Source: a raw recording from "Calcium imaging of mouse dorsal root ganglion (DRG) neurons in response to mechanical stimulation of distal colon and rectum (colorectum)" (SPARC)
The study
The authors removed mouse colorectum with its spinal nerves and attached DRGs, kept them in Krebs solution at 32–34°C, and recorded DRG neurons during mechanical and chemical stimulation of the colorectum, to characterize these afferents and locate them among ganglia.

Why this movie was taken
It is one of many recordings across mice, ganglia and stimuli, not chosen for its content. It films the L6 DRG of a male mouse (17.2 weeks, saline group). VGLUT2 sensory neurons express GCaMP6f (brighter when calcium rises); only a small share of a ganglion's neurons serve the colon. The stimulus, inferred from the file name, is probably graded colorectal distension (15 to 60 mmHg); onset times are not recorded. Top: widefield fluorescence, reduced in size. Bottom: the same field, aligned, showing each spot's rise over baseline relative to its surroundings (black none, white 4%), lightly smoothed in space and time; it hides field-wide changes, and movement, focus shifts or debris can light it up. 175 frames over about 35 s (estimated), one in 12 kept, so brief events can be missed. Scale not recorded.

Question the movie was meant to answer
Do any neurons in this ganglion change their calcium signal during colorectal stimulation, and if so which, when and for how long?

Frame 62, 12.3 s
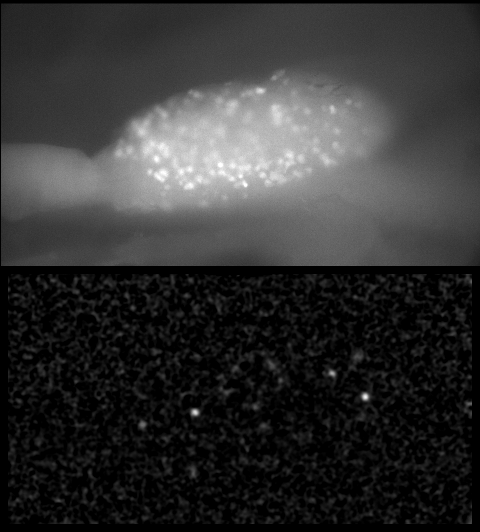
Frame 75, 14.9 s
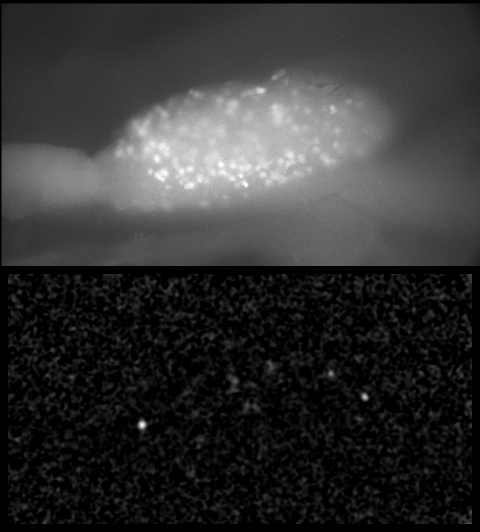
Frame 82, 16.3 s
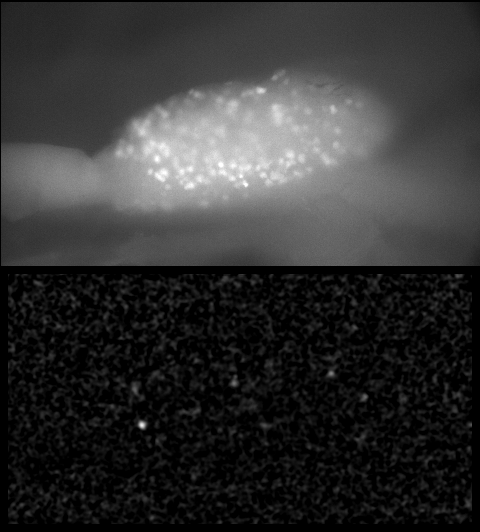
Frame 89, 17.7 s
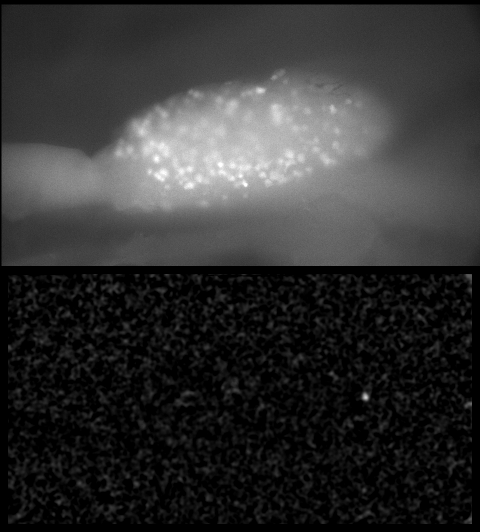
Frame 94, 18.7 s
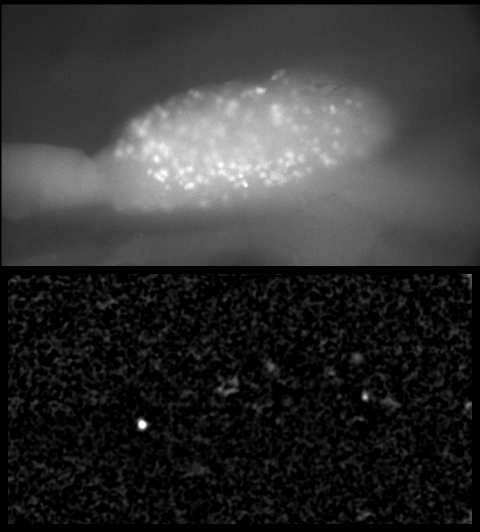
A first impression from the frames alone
One afferent switches on with each later displacement and is recruited faster and more steeply each time. Seen: this cell is silent in the first displaced period, then responds in the next three and goes dark in each interval between them. Its onset changes across periods. In the second, calcium starts about 0.4 s after the displacement and creeps up for about 1.5 s before jumping near 13.5 s. In the third it is dim at 17.9 s and near 6% at 18.1 s. In the fourth it is already rising at 24.3 s, within a frame or so of the movement. Each decay begins within about 0.4 s of the tissue moving back. Established: afferents that encode stretch usually fire sooner and faster as intensity rises, and spike rate drives somatic calcium. Inference: the cell has a threshold above the first step and codes step intensity by recruitment speed. Sensitization by the preceding steps could look the same, because step order and step strength rise together here.

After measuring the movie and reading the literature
Gut-stretch neuron changes its threshold between two runs
A sensory neuron that ignored the first stretch of the bowel and answered the next three did not keep speeding up step by step, and in a second run of the same test what appears to be the same neuron already answered the first stretch.

The tests this claim most needs, random step order and a recorded pressure, cannot be run here, and the test that could be run went against it: the neuron does not speed up at each step. Everything below concerns one neuron in two ascending runs.

The neuron is real. A compact spot beside the crowded group stays dark through the first displacement and lights in the next three, with mean rises of 0.3, 3.7, 6.3 and 5.3% against a 99% null limit of 0.4 to 0.8%. Unresampled pixels give the same pattern, with no saturation or repeated frames. The alignment border shows four growing plateaus of tissue movement, matching the published 5-s steps.

Half-rise shortened from 1.37 to 0.42 s between steps 2 and 3, but was 0.62 s in step 4; slope was 5.2, 8.2 and 7.1 %/s. So acceleration holds in one of two changes. Decay starts at release in one of three periods; in the other two the signal falls during the hold. Adaptation, fading firing or falling wall tension could each do that.

In a second distension run of the same ganglion a response sits within 0.08 px of the predicted position. It already answers the first step, late and raggedly (3.8%). Slope is then flat at 10.6 to 11.3 %/s, though half-rise still shortens from 0.70 to 0.42 s between steps 2 and 3. Neither of two shear movies shows a sustained response. Scaling predicts 2.5% for the missing step-1 response, where 0.28% was seen, so blur alone does not explain it.

The account I favour, at about 0.6, is threshold plus ceiling: a late, irregular response just above threshold, then a rise whose speed saturates. This lab reports low firing near threshold. The remaining shortening in half-rise, and the lower mean response in step 4 than in step 3, do not fit neatly. Sensitization within a run is weakened, not excluded. The authors warn that size and rate of large GCaMP6f transients do not measure firing, so slope should not be read as an intensity code.

What is left is a moved threshold: high-threshold by the paper's rule (PMC7991386) in one run, low-threshold in the other. That is 1 of 1 securely matched cell, or 1 of 3 responding in both runs by a loose match. Run order and pressure are unknown and two stacked neurons cannot be excluded. Skin afferents retested this way were stable. I found no gut retest in the papers opened.

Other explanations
1. Sensitization by earlier steps within a run (about 0.2 as main cause). For: step 3 beats step 2 in half-rise in both runs. Against: step 4 does not beat step 3 in either run. Untestable: both runs ascend.

2. Sensitization, tissue creep or unequal pressure BETWEEN runs explains the moved threshold (about 0.5 for some such cause; order and pressure unrecorded). Against a general shift: of 20 spots responding in either run, 11 exceeded the null only in the main run, 6 only in Lyr2_2, 3 in both. Focus differs, so lost cells need not be silent.

3. Defocus hides a step-1 response in the main movie (about 0.1). For: the response is broader and half as high at its centre there. Against: scaling Lyr2_2 by steps 3-4 predicts 2.5%, 0.28% was seen, no disc size rescues it (0.55, 0.29, 0.19%), and general sharpness near the cell is equal (12.93 and 12.96).

4. Two neurons stacked in depth (about 0.1). The 0.08 px match argues against it; widefield cannot exclude it.

5. Residual calcium primes step 3 (contributing, about 0.2). About 1% carries over in the ratio trace; not separable here.

6. Movement or focus artefact (<0.03): excluded by null discs, unresampled pixels and the fixed compact spot.

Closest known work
NEAREST: PMC7991386 (opened, read in part), same preparation, protocol and lab. Same: a neuron silent at 15 mmHg and active at 30-60 mmHg is its HT-muscular class. Left as new: one cell that would be scored HT in one run and LT in the other; no retest of a cell found in the text read.

PMC6513768 (opened, read in part): 791 colorectal afferents, LT/HT classes by a 20 mmHg cut, and low firing near threshold, a few spikes during seconds-long stimuli. Same: explains a late, ragged near-threshold response. Different: no within-cell latency by step and no stability of class across runs found.

PMC5117853 (opened, passages only): skin afferents imaged with GCaMP3 in vivo; amplitude grows with force and is stable at 30 min without inflammation. Same: graded somatic response, retest design. Different: skin, not gut; group stability, whereas this one cell's effective threshold differed between runs.

PMC3791392 (opened, passages only): stretch-activated firing of mouse colon spinal afferent endings; the passages read give no per-step latency.

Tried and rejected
Direct tracking of the upper panel failed to give displacement because it is already aligned (residual +/-0.25 px); border width was used instead. A 3-SD onset detector gave unstable latencies where residual calcium sloped before the step; replaced by bootstrapped half-rise and slope. Lyr2_2 is not the same run seen by a second camera: step timings differ (11.3-16.5 against 11.1-16.0 s) and so does step-1 activity. Acceleration in other cells: of 8 tested, (229,125) in the main movie shows half-rise 3.2, 0.4, 0.3, 0.3 s at about 1% amplitude, too weak to count, and none of the other 7 shortens at every step. Retest of threshold across cells: only 3 of 20 spots respond in both runs and only the target matches in position, so no population claim is possible. Some of the 20 weak spots may be dust or alignment residue. Keeping one frame in 12 cannot by itself hide a 5-s response, but single spikes and sub-0.2-s timing are beyond this file. Ten searches found no per-step latency study of single colorectal afferents; absence from an open-access search is weak evidence.

